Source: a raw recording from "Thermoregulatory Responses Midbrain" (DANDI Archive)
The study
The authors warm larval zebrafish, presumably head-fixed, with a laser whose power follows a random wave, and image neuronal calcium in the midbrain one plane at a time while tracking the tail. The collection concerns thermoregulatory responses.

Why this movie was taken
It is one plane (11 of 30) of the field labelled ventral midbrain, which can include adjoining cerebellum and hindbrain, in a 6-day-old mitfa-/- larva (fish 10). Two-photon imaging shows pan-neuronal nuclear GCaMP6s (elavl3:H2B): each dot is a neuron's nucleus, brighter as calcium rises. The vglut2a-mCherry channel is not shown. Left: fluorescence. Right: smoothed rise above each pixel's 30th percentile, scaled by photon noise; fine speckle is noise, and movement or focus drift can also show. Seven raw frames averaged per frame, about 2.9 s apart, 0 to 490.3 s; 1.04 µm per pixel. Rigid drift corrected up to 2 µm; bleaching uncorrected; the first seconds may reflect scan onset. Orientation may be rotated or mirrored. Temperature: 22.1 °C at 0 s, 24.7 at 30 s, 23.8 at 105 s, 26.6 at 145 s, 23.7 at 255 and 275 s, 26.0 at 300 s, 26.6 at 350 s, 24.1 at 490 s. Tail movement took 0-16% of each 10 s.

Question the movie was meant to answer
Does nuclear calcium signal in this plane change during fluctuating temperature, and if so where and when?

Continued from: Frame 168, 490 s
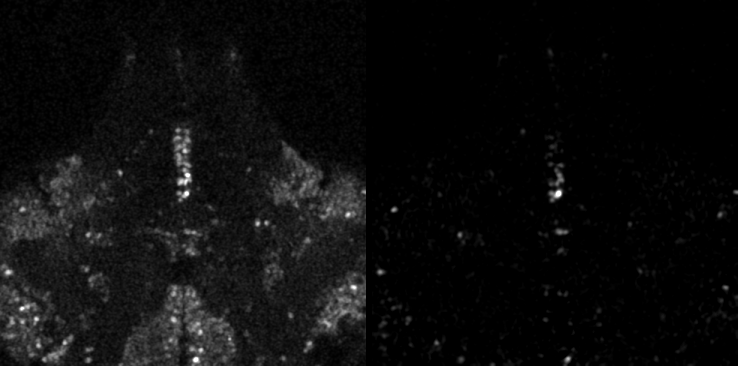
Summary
Neurons in this plane report firing through calcium that enters the nucleus and clears over seconds. The hindbrain probably lies at the narrow end, so the large midline and lateral masses are toward the forebrain. Most neurons were elevated at 0 s and fell by about 12 s, probably after a scan-onset response, since other larvae also start brighter; one lateral mass stayed active until about 29 s. Mirror-image inner-flank groups burst together at 70 s and were mostly quiet by 79 s, while one member stayed active from 18 s to about 120 s. One lateral mass was strongly active at 100-126 s. The forward midline mass rose near 30, 103, 144, 179-206 and 291-299 s, in one half at 358-361 s, then near 390 and 465 s. The forward half of the midline column, with the band ahead of it, was active in steps from 223 to 285 s and again near 385, 408, 440 and 470 s, each time as the fish cooled. By 490 s the midline mass and band were quieting, while column neurons stayed active. Focus shifts probably contributed to several changes.

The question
Yes for change, and partly for temperature. After about 200 s, calcium in the column's forward half and the band mirrors temperature, with a correlation near -0.8 and no measurable delay at 2.9 s sampling; shifting one record against the other gives at most about -0.25. It rises near 23.7-24.0 °C, falls near 26 °C, and follows even half-degree steps. The column's hindbrain half does the reverse more weakly. The forward midline mass is only loosely tied to warmth: it rises near 30, 144, 291 and 390 s with warming, but also at 103, 361 and 465 s without it. The cause is not settled. Column and band stayed quiet near 24 °C at 40-60 and 100-110 s, and another larva with a similar column showed no such relation. The column's outline also changes with temperature, so heating may move it in depth. The flanks and lateral masses show no sideways motion that follows temperature. Tail movement was also more frequent after 140 s.

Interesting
1. Mirror-image inner-flank groups fire together at 70 s, near where small bilateral groups rose at 18 s and, weakly, at 206 s. They may be premotor or arousal-related neurons. I am confident of the burst, but unsure of its role. Aligning it with tail movements, checking vglut2a-mCherry and ablating the cells would test this.

2. The column's forward half and the band are active in cool spells, yet separate at 490 s. Cool-driven input to both is a candidate. I am confident of the association, but not of its cause. Volumetric imaging with a calcium-insensitive nuclear label during the same temperature steps would separate firing from movement.

3. One half of the forward midline mass dominates at 361 s, and rear nuclei of the lateral masses alternate sides near 300 and 400 s. In other larval zebrafish work, a hindbrain population alternates sides and biases turn direction (PMC4841782), persisting for less time in warmer water (PMC10171858). A link is a guess: these masses probably lie in front of the hindbrain, and tissue tilt is a serious alternative. Atlas registration and left-right correlation with turn direction, across held temperatures, would test it.

